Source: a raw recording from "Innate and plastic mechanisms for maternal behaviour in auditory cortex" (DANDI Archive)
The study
Mouse pups away from the nest emit ultrasonic distress calls, and virgin females can learn to retrieve them while co-housed with a mother and litter. The authors imaged calcium in excitatory or inhibitory neurons of female auditory cortex during tones, pup calls and time-morphed calls, to ask how much of the sensitivity to calls is innate and how experience and oxytocin shape it.

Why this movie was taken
It is a baseline recording from mouse NV36 (C57BL/6), a pup-naive virgin female, before co-housing; the same mouse was also imaged after it began retrieving. In vivo two-photon imaging of a calcium indicator (name not recorded) in excitatory neurons; a cell brightens as calcium rises with firing. One grey panel. Prototypical calls (most common interval between syllables) and non-prototypical calls were played; the session label lists j1a, j8a and j3a, of which the notes class j8a as prototypical. Sound times are not stored. The clip is 59.14 s, 232 frames about 0.26 s apart, from within a 1,220-frame recording. A 3-frame running mean (0.8 s) and slight smoothing blur fast changes; contrast is fixed; motion and bleaching are uncorrected. Scale not recorded; the picture may be rotated or mirrored.

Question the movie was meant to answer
Does the brightness of individual cells or of the background change while calls are played, and if so where, when and for how long?

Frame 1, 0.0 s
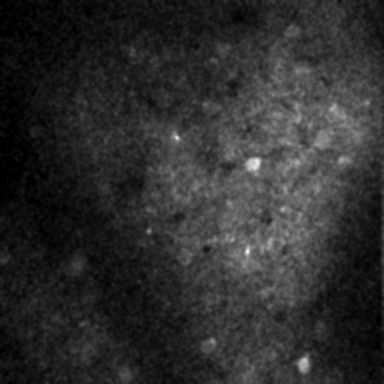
These are excitatory neurons in the auditory cortex of a pup-naive virgin female, embedded in neuropil, the mesh of dendrites and axons through which they talk. Sound reaches them through the thalamus and local circuits; each spike opens voltage-gated calcium channels, and the indicator turns the calcium that enters into light that outlasts the spike. In other work, upper-layer auditory cortex fires sparsely, so a call would be expected to light a few cells briefly, while shared input may lift the neuropil. The experiment asks whether, before any maternal experience, these cells already respond to pup calls and favour the prototypical syllable timing.

At this moment most of the population looks quiet: many cell bodies barely rise above the neuropil, and one shows a brighter rim around a dim centre, as expected when indicator stays out of the nucleus. Two compact cell bodies, one within the brightest neuropil and one well away from it, stand out. They may be firing, or may simply hold much indicator or chronically high calcium; only change over time can separate these. The tiny bright spots could be processes cut in cross-section or autofluorescent granules. Dark gaps are probably vessels or unlabelled cells, and the uneven neuropil probably reflects patchy expression or optical access, rather than a map of activity.

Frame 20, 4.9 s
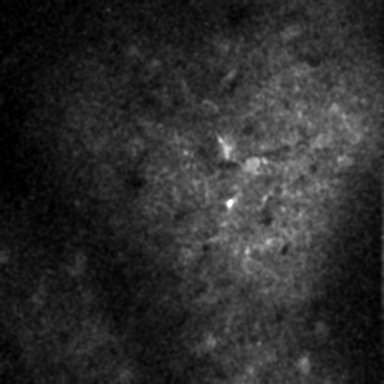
Separate compartments of the network are active at different times, with no clear rise across the neuropil. The two cell bodies that stood out at the start fade over several seconds, and the central one now shows a dimmer, more even disc. This suggests they had fired before the clip began and are clearing calcium through pumps and buffers. The one far from the bright neuropil briefly brightens again at about 3.6 s, which a bleaching or steadily bright cell would not do, so it has probably fired again.

The small spots come and go: the one below the central cell brightens by 0.8 s, is lost by 2.6 s, flashes at 4.1 s and is dim again by 4.9 s. Stable autofluorescent granules would not do this, so that earlier suggestion now looks unlikely for this spot; brief calcium entry in dendrites or boutons fits better.

Between 4.1 and 4.9 s, a tapered structure beside the central cell and a compact spot with a short process light up, probably dendrites of neurons receiving a burst or firing. Without sound times, a call response cannot be told from spontaneous activity.

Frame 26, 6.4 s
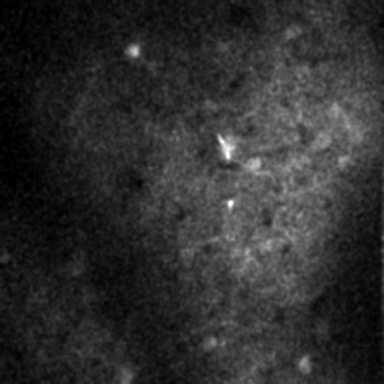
One excitatory neuron, well away from the brightest neuropil, has probably begun to fire. Its soma is barely visible until 5.4 s, emerges at 5.6 s and is still brightening at 6.4 s, while most other somata and the broad neuropil do not rise with it. A climb over several frames fits calcium building up through a short run of spikes, although the averaging stretches the onset. One cell lighting up alone fits sparse firing, but cannot be assigned to a call.

The tapered structure keeps a high calcium load, so its signal is sustained rather than a brief flash. Between 4.9 and 5.6 s a thin neurite shows from its base toward and along the central cell, then fades while the thicker part stays bright. The central cell itself stays level, so this is probably the proximal dendrite of a second neuron whose fine branch passes close by. The compact spot below the central cell also holds its load, and a long, fine neurite appears faintly deeper in the neuropil. The dark gaps and quiet somata around these structures keep their outlines, so calcium entry explains them better than tissue movement.

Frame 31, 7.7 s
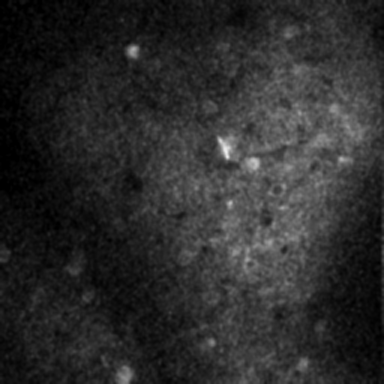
Two neurons far apart fire in turn, while cells that fired earlier clear their calcium. The distant soma that began at 5.6 s peaks at about 6.7 s and is already declining by 7.7 s. Near the opposite edge of the field, another soma climbs from about 6.1 s and is at its brightest around 7.7 s. Their different timing, with no rise in the neuropil between them, fits separate spike runs rather than one shared volley, so the firing inferred at 6.4 s stands.

The tapered structure peaks around 7.2 s and then dims, losing its side branch first so that a straight rod remains; thin branches load less and usually clear sooner. The spot below the central cell falls steadily from about 6.9 s. The faint ring with a dark centre below the central cell is probably a quiet neuron with indicator in its cytoplasm, close to the limit of what can be seen above noise. The surrounding gaps and somata keep their places, so these changes report calcium and not a new slice of tissue. No call response can be identified.

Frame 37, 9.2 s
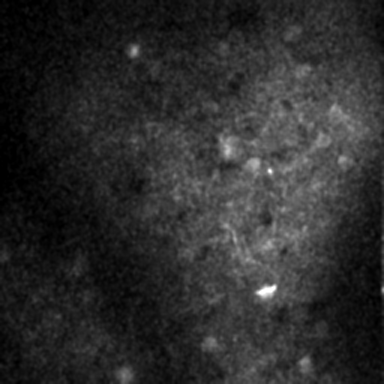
Brief, bright signals appear one after another in small compartments, while the neuropil as a whole does not rise. A spot beside the central cell emerges at 7.9 s, peaks around 8.4 to 8.7 s and is fading by 9.2 s. A thin process nearby is clear only around 8.4 to 8.7 s. Farther below, a short irregular structure emerges at 8.7 s and outshines every soma by 9.2 s.

The rapid onset of each, in an otherwise unchanged scene, fits calcium entering a dendrite or bouton: a spot that size needs only a short burst of spikes or a local synaptic event. The rod beside the central cell gives way to a broader, soma-like patch, probably because its fine process has cleared while the cell body behind it is still emptying. Two somata far from the bright neuropil dim after their own bursts. No coordinated somatic response to a call is evident.

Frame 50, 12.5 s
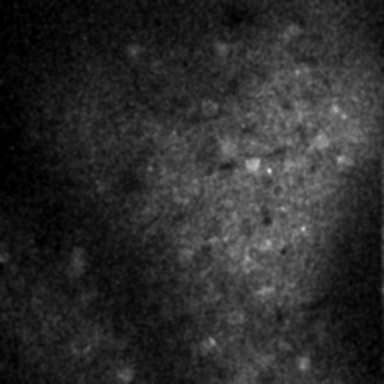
The brightest compartment returns toward baseline without spreading. The irregular structure holds its peak to about 9.7 s, then loses half its signal in about 1.3 s and most of the rest over three seconds, keeping its place and outline. A fast rise and slower decay fit a calcium load being pumped and buffered away, probably in a dendrite.

The spot beside the central cell falls close to baseline by about 11 s and brightens again at 12.0 s in exactly the same place. It has probably been loaded a second time, as a bouton or dendritic site would be when its neuron or its input fires again.

Two somata outside the brightest neuropil, on opposite sides, brighten together: both start near 9.7 to 10.0 s, peak at about 10.5 s and then dim. This is a real co-activation, which could be shared input or coincidence. There is no general neuropil rise, and without sound times a shared call response is unproven.

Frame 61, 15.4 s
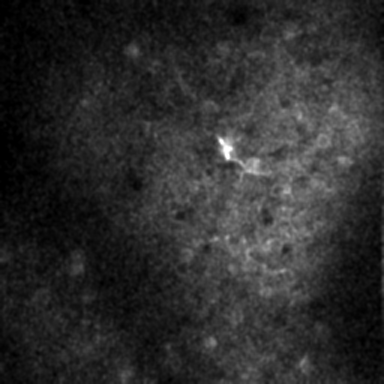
Two different neurons fire in turn. First, a soma in the lower part of the field goes from barely visible at 12.5 s to a bright, dark-centred ring by 13.1 s, peaks at 13.3 s and is a faint outline by 14.3 s. Its neighbours change little, so this is the most convincing somatic calcium transient so far, probably a short burst of spikes; the signal halves in under a second.

Then the tapered structure beside the central cell gains streaks by 14.8 s, and by 15.4 s it is a very bright, thick process with thin branches passing along the central cell. Its position, shape and fine branch match those seen at about 5 s, so the same neuron has probably fired again, and calcium is filling its proximal dendrite. The central cell stays close to its own baseline, which argues that the branch passing it belongs to the other neuron.

The small companion spot beside the central cell flashes once more at about 13.6 s and clears by 14.5 s, and a short branched neurite lower in the neuropil lights briefly near 15 s. The broad neuropil does not rise, and neither somatic event can be tied to a call.

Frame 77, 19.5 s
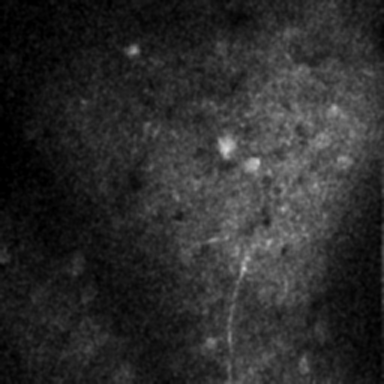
One neuron's prolonged signal subsides while two somata fire briefly and a long, fine neurite lights up. The thick process beside the central cell stays intense to about 16.6 s, loses its thin branches by 18.2 s and softens into a rounded patch by 19.5 s. Thin branches clear calcium faster because they have more membrane per volume, leaving the slower cell body and its thickest dendrite; the patch is therefore probably a soma with its proximal dendrite, rather than the dendrite alone I suggested.

The central cell has a small transient of its own, peaking at 18.4 s around a dimmer nucleus and over within about a second. A distant soma brightens in the same second, at 18.2 to 18.9 s. Nearby quiet cells and gaps do not change, so both probably fired a few spikes, and a shared input is possible.

The beaded neurite, absent at 18.7 s, is visible along a long stretch by 19.5 s. It is probably an axon or slender dendrite lit by propagating spikes, along the same course as the faint neurite seen at about 5.5 s. The broad neuropil shows no clear rise to suggest a shared call response.

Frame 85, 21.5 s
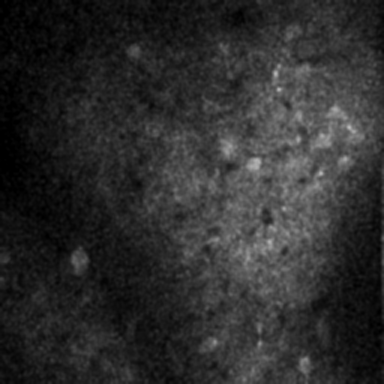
Fine processes gain and lose calcium within a second or so, while the somata change more modestly. The long neurite is still clear at 19.7 s, then fades along its whole length and is gone by 20.5 s. Such a thin neurite would clear a brief, spike-driven calcium load this fast, and losing signal along its whole length together fits one spike burst that had travelled through it.

Beaded fragments then appear between the central cell and its neighbours at 20.7 s, and in several separate places by 21.2 s, some of them strung in a row as beads of one process would be. They are probably axonal boutons or dendritic segments loading in quick succession, but whether they belong to one neuron or several is not visible.

The patch beside the central cell keeps dimming, consistent with continued clearance. Far outside the bright neuropil, an oval soma rises from faint at 20.7 s to distinct by 21.5 s. It brightened in the same way at about 10 s, so it is probably firing again. The neuropil still shows no clear broad rise.

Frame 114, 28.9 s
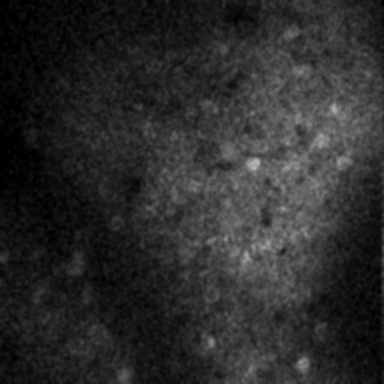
A short stretch of one neurite takes on a strong calcium load and clears it, as several other cells brighten around the same time. Its two beads, faint at 21.5 s, outshine every soma by 22.8 s, dim by 24.1 s with a half-time of about 1.5 s and are nearly gone by 26.4 s. They are probably boutons or dendritic swellings loaded by a spike burst.

The oval soma far from the bright neuropil peaks near 22 s and fades over about two seconds, and a distant upper soma and a lower soma near the edge also brighten by about 22.2 s. The neuropil rises by several percent at 22.3 to 22.5 s in parts of the field, though hardly in its brightest part. This may be a weak, patchy shared input, but it is brief and close to the limit of detection.

Another soma near the field edge comes up from 24.1 s and stays bright for two to three seconds. The lower edge soma fires more strongly, peaking at 26.9 s and declining by 28.9 s. The patch beside the central cell subsides to a faint disc. None of these events can be assigned to a call.

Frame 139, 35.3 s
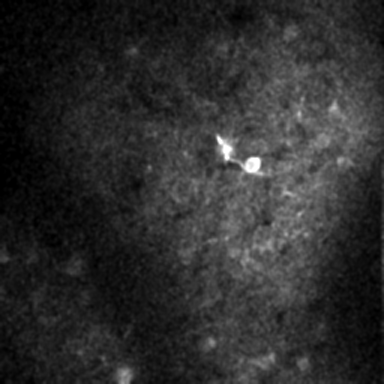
Two adjoining parts of the network light up together after several quiet seconds, and two other neurons join them. The central cell and the patch beside it begin to brighten by 34.3 s, and by 35.3 s both far outshine every other structure. The central cell's cytoplasm is intensely bright around a dimmer nucleus, and the patch has become a thick, tapered process. So large a rise probably reflects bursts of spikes opening calcium channels. In the same second a soma near the field edge climbs to a bright body, and a soma below the bright neuropil starts to rise, so these cells may be sharing an input.

A thin neurite runs from the thick process under the central cell and beyond it, much as at 15.4 s. The same neuron has therefore probably fired again, this time with the central cell. The two may be one cell, connected partners or neurons sharing input; contact alone cannot decide.

A distant soma emerges by 31.0 s, is brightest near 31.5 s and fades by about 34 s, as after a short burst. The neuropil does not rise broadly, and no call can be assigned.

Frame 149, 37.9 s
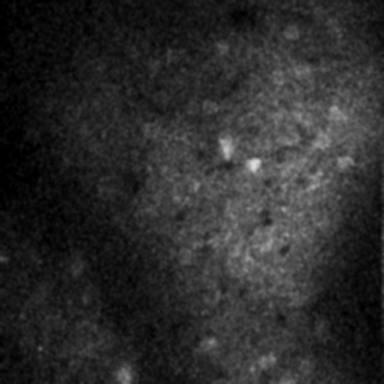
The central cell and the thick process beside it finish their shared burst and clear calcium together, while two more distant cells peak just after them. The first two stay near peak to about 35.8 s, when the central cell's dimmer nucleus is briefly lost in the glare. They then decline from 36.1 s, and by 37.9 s they are much dimmer but still brighter than most of their neighbours. The central soma loses half its signal in about one second and the thick process in about two, as pumps and buffers would after spiking has slowed or stopped. The soma near the field edge peaks at about 35.8 s and the soma below the bright neuropil at about 36.4 s before both fade, so at least four neurons were active within some two seconds.

The thin neurite under the central cell weakens by 36.1 s and is gone by 36.6 s, while the thicker compartments still glow, the same order as after the 15.4 s event. That supports faster clearance in thin branches. The joint firing suggests common drive or one cell, but the central cell did not rise equally at 15.4 s, so two neurons seem likelier. The neuropil stays level, giving no sign of a widespread call response.

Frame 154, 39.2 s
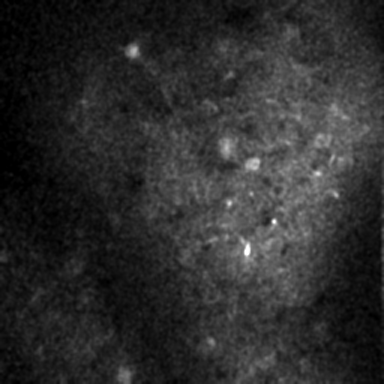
One distant neuron starts to fire while several small compartments in the bright neuropil load with calcium in quick succession. The distant soma, in the darker tissue, emerges at 38.7 s and is still brightening at 39.2 s; from 38.9 s a faint process leads from it toward the bright neuropil. Soma and apparent dendrite rising together fit spikes spreading back into the dendrite.

Nearer the central cell, one spot appears at 38.1 s and fades after 38.7 s, a second appears at 38.4 s, and a third beside a dark gap is still rising. A short streak with a thin branch outshines every soma by 38.9 s, at the same site that flashed at 0.8 and 4.1 s, and other small spots near the edge of the bright neuropil are coming up at 39.2 s. Because the dark gaps and quiet somata keep their outlines, these are probably dendrites or boutons loading with calcium. So many starting within a second suggests that several axons or dendrites share a burst of input.

The central cell and thick process keep clearing calcium. The neuropil as a whole does not rise, so no broad call response is evident.

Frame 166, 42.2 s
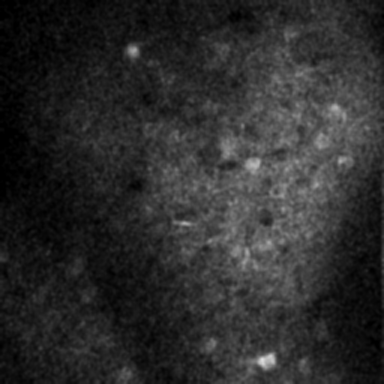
A neuron below the bright neuropil has fired strongly, probably in two bursts. Its soma goes from a faint patch at 39.7 s to a bright body with a short process by 40.2 s, peaks near 40.7 s, dips, and rises again to a second peak near 42.0 s. The process is mostly lost by 41.7 s while the soma holds, as expected if a thin dendrite clears calcium sooner. A fainter soma beside it rises by 40.7 s, so some shared input is possible. The distant soma climbs to its own peak at about 40.7 s and then dims, fitting the end of its firing.

The short streak and several small spots across the neuropil reach their peaks within about half a second, between 39.2 and 39.7 s, and decline together by 41 s. Their common timing in separate places suggests a brief shared input to dendrites or boutons. A spot above the central cell follows, lasting from 40.2 to 41.7 s, and another short neurite appears at 41.7 s. The neuropil does not rise broadly, so no call response can be assigned.

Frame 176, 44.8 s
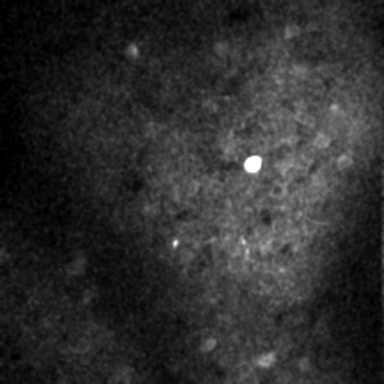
The central neuron fires a strong burst, this time without its neighbour. Its soma is still dim at 44.0 s, becomes an intense cytoplasmic ring around a darker nucleus by 44.3 s, and by 44.8 s is bright throughout. So steep a rise in one cell, while adjacent somata and dark gaps barely change, is the clearest somatic calcium transient so far and cannot be explained by refocusing. The nucleus is probably hidden by display saturation, so the true peak is unknown.

The patch beside it, which flared with it at 35.3 s, stays faint. This favours two separate neurons that sometimes share drive over a single cell.

A small spot in the lower neuropil appears with the burst, and a short beaded process brightens by 44.8 s; whether they belong to this cell is unknown. The lower soma fades gradually after 43.0 s, consistent with clearance. The neuropil stays level, and no call can be assigned.

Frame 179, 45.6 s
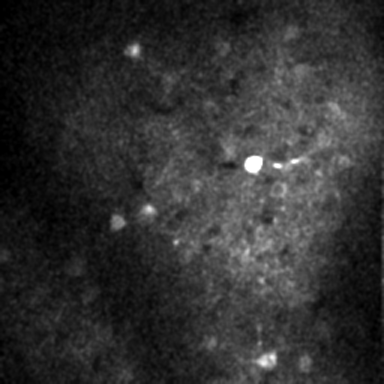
Several separated neurons and the neuropil around them brighten together within about half a second, the clearest shared activity so far. Two somata at the edge of the bright neuropil, one barely visible and one absent at 45.1 s, are distinct by 45.3 s and brighter at 45.6 s. The lower soma brightens again along with short processes and a pair of beads near it, and the distant upper soma also rises. The bright neuropil climbs from about 44.8 s to nearly a tenth above its usual level by 45.6 s. Such a rise reports many axons and dendrites active at once, so these cells are probably receiving common input. The dark gaps and quiet somata keep their positions, so refocusing does not explain it.

The central neuron stays at display saturation, so continued firing cannot be separated from slow clearance. On the side away from the patch that flared at 35.3 s, a process appears faintly at 45.1 s and is intense, with a thin extension, by 45.6 s. It may be the central cell's own dendrite taking extra load, or another neuron's. The earlier patch stays quiet, which still favours two neurons.

Without sound times, this shared event could be a call response or spontaneous.

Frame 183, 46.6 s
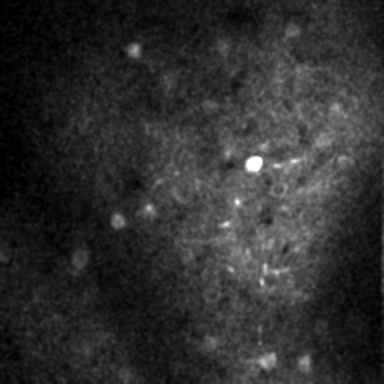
The shared activity peaks and begins to decay, while a few cells and fine processes join late. The neuropil is highest at about 45.8 s, roughly a tenth above its usual level, and has lost half of that rise by 46.6 s. The two somata at its edge and the lower soma peak in the same frames and all dim by 46.6 s. Common timing of onset, peak and decline across neuropil and separate cells fits a brief volley of input, too brief to keep these neurons firing.

A neighbour of the lower soma peaks slightly later, near 46.1 s, and an oval distant soma emerges at 46.3 s. From 46.3 s, two spots below the central cell and a branched neurite deeper in the neuropil also light up together. These may be later links in the same network event, or independent firing.

The central neuron still holds a very high calcium load, but its saturated area has begun to shrink. The process on its far side stays intense to 45.8 s, then thins and dims by 46.6 s. A thin dendrite clearing sooner than its soma would look like this, so it may belong to the central cell. No call can be assigned without sound times.

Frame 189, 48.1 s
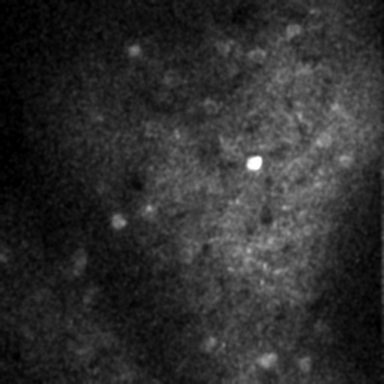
The central neuron is slowly clearing a very large calcium load while the activity around it returns to baseline. Its soma has been at or near display saturation for almost four seconds, whereas the burst at 35.3 s was well into decline within two, which suggests a much larger load or some continued spiking. Its saturated area is only about half its peak by 48.1 s, so pumping now exceeds entry.

The neuropil keeps falling from its peak and is within a few percent of its usual level by 48.1 s, so the shared event lasted about three seconds in all. The process beyond the central cell fades to near background by about 47.4 s, and the two spots below it by the same time. Deeper in the neuropil, another spot appears at 46.9 s, peaks around 47.1 to 47.4 s and then fades, while the branched neurite holds to about 47.6 s before dimming. It follows the same course as the branched neurite seen near 15 s, so this is one structure loaded again.

The oval distant soma peaks near 47 s and dims. Their staggered timing fits separate local calcium loads following the shared event. Whether a call drove it cannot be told.

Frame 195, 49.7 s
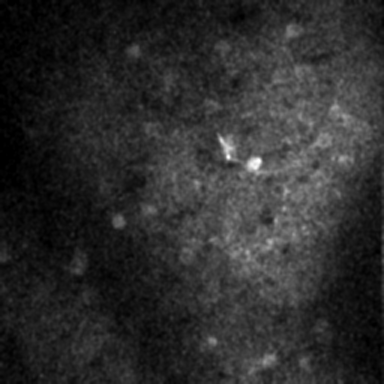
The central neuron keeps clearing its calcium, while the cell beside it fires again. The central soma's saturated core shrinks steadily, is small by 48.9 s and shows a mottled, dimmer interior by 49.4 s, though the cell remains bright. Calcium entry has fallen below the rate of pumping.

The tapered patch that flared at 35.3 s, quiet through the shared activity at 45.6 s, is faint to 48.9 s, starts to rise at 49.2 s and is intense by 49.7 s. A thin neurite leads from it to the central cell and a faint line continues beneath, as in the events at 15.4 and 35.3 s. A rise during the central soma's decline favours a separate neuron whose neurite passes the central cell. It is not the process on the central cell's other side, which is now dark.

Several somata that took part at 45.6 s are dimming toward baseline, as expected while they clear calcium. The neuropil is back at its usual level by about 48.9 s and does not rise with this cell, so this is a single neuron's event and not a shared response.

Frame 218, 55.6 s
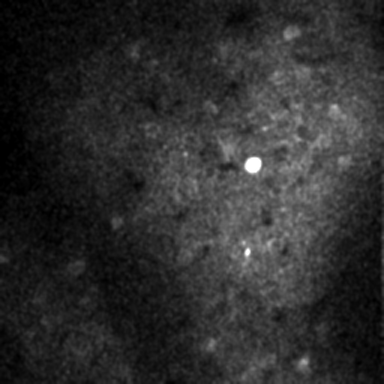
The central neuron fires another strong burst before its previous calcium load has fully cleared. Its soma dims to about 52.0 s, is back at display saturation by 52.7 s and stays there through 55.6 s. Its immediate neighbours do not jump with it, so refocusing cannot explain this rise. Sustained spiking or slow clearance of a large load could hold it high.

The cell beside it does the opposite: it peaks at about 50 s, fades and stays a faint patch throughout the new burst. That strengthens the case for a separate neuron. On the central cell's other side, the process that lit at 45.6 s brightens together with the soma at 52.5 to 54.0 s and dims by 54.5 s while the soma stays high. It has now risen in both of the soma's last two bursts, so it is probably one of this cell's own dendrites or its axon, clearing sooner.

One of the two somata at the edge of the neuropil that were active at 45.6 s fires again, peaking near 53.3 s, and a ringed soma brightens briefly at 52.7 s. By 55.6 s a spot in the lower neuropil lights sharply and a soma near the field edge brightens. The neuropil shows no sustained broad rise, and no call can be assigned.

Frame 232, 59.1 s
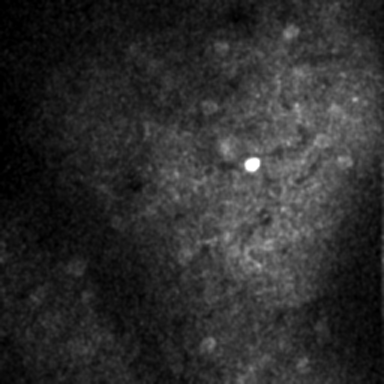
The central neuron still holds a very high calcium load more than six seconds after its burst began, longer than at 44.3 s. Its saturated area shrinks until about 55.8 s, grows again at 56.3 to 56.8 s and is then about 40% below its peak by 59.1 s. The rebound suggests that renewed spiking topped up the load before clearance resumed.

The cell beside it has a smaller transient of its own: the patch and its short tapered process brighten from 56.1 s, peak near 56.8 s and fade by 58.6 s. By 59.1 s a rounded, soma-like disc remains, supporting a separate neuron with its own cell body. Its timing matches the central cell's rebound, so the two may have shared a drive here as at 35.3 s.

The lower neuropil spot clears by about 57.3 s, and the soma near the field edge dims later. The neuropil stays level here. Across the clip, activity is mostly sparse and cell-specific, lasting about one to several seconds, with one shared event at about 45.6 s that also raised the neuropil; without sound times it cannot show whether calls drove any of it.

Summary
Excitatory neurons in auditory cortex take up calcium when they spike and then pump it out, so the indicator reports firing as a slower rise and fall. Most of this pup-naive female's neurons stayed quiet most of the time, and activity was mainly sparse and cell-specific. A lower soma flashed at 13.3 s. Another fired at about 36.4 s, at 40.2 to 42.2 s and again at 45.6 s. Two beads of a neurite loaded and cleared at 22.8 to 26.4 s, and several small dendritic or axonal sites peaked together at 39.2 to 39.7 s.

The cell beside the central neuron fired at about 5 to 7, 15.4, 35.3, 49.9 and 56.8 s. The central neuron had a small transient at 18.4 s, burst with that partner at 35.3 s, and burst without it from 44.3 s and from 52.5 s, still saturating the display at 59.1 s. A process on the central neuron's other side lit in both later bursts and may be its own dendrite. At about 45.6 s several separated cells and the neuropil rose together. Apart from small sideways jitter the imaged slice stayed put, so these appearances and disappearances are mostly calcium and not changes of depth.

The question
Yes for brightness, no for the link to calls. Individual cells clearly change: the central neuron and its partner at 35.3 s (about two to three seconds, with two other somata), the central neuron from 44.3 s (at or near saturation for over four seconds, then slowly clearing) and from 52.5 s to the end, and the lower soma at 40.2 to 42.2 s. The background changes clearly once. Neuropil across the bright region and beyond begins to rise at about 44.8 s, peaks about 10% above baseline at 45.8 s, halves by 46.6 s and is back by about 48.9 s, while two somata at its edge, the lower soma and its neighbour, and the distant upper soma peak within about half a second of each other. A weaker, patchy rise of several percent occurs near 22.3 s. Without sound times, the movie cannot say whether calls drove any of this, or whether prototypical timing mattered.

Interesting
1. The central neuron's bursts began near 34.3, 44.3 and 52.2 s, and the later two lasted longer. In another study, prolonged bursts marked about 5% of layer 2/3 auditory neurons after sound training and were largely absent in untrained mice (PMC7459331), so their cause in a naive mouse deserves a check. It could be repeated stimuli, rising excitability, or an unhealthy or overloaded cell. The bursts are secure; the pattern, from three events, is weak. Align the full 1,220 frames to sound times, and check unsaturated data and nuclear indicator.

2. The shared event at 45.6 s involves more cells at once than expected if each fired independently. It could be a sound response, a spontaneous population burst or a change of arousal. I am confident that it happened and not of its cause. Test with sound times, running and pupil records, and repeats across trials.

3. The partner sends a neurite beneath the central neuron, yet the two fire together only sometimes. They may share input, or one may drive the other weakly. I am fairly confident there are two cells, but not that they are connected. Test with a depth stack, trial-by-trial correlation and paired or optogenetic stimulation.

4. Thin processes lost signal before thicker parts (15.4 to 18.2 s, 36.1 to 36.6 s, 41.7 s), as expected if calcium decays more slowly in the larger soma than in its dendrites (PMC6664352), and beads lit without a visible active soma (22.8 s). Confidence is moderate, because thin processes are dimmer and reach the noise sooner. Test with fast volumetric imaging and a calcium-insensitive structural label.

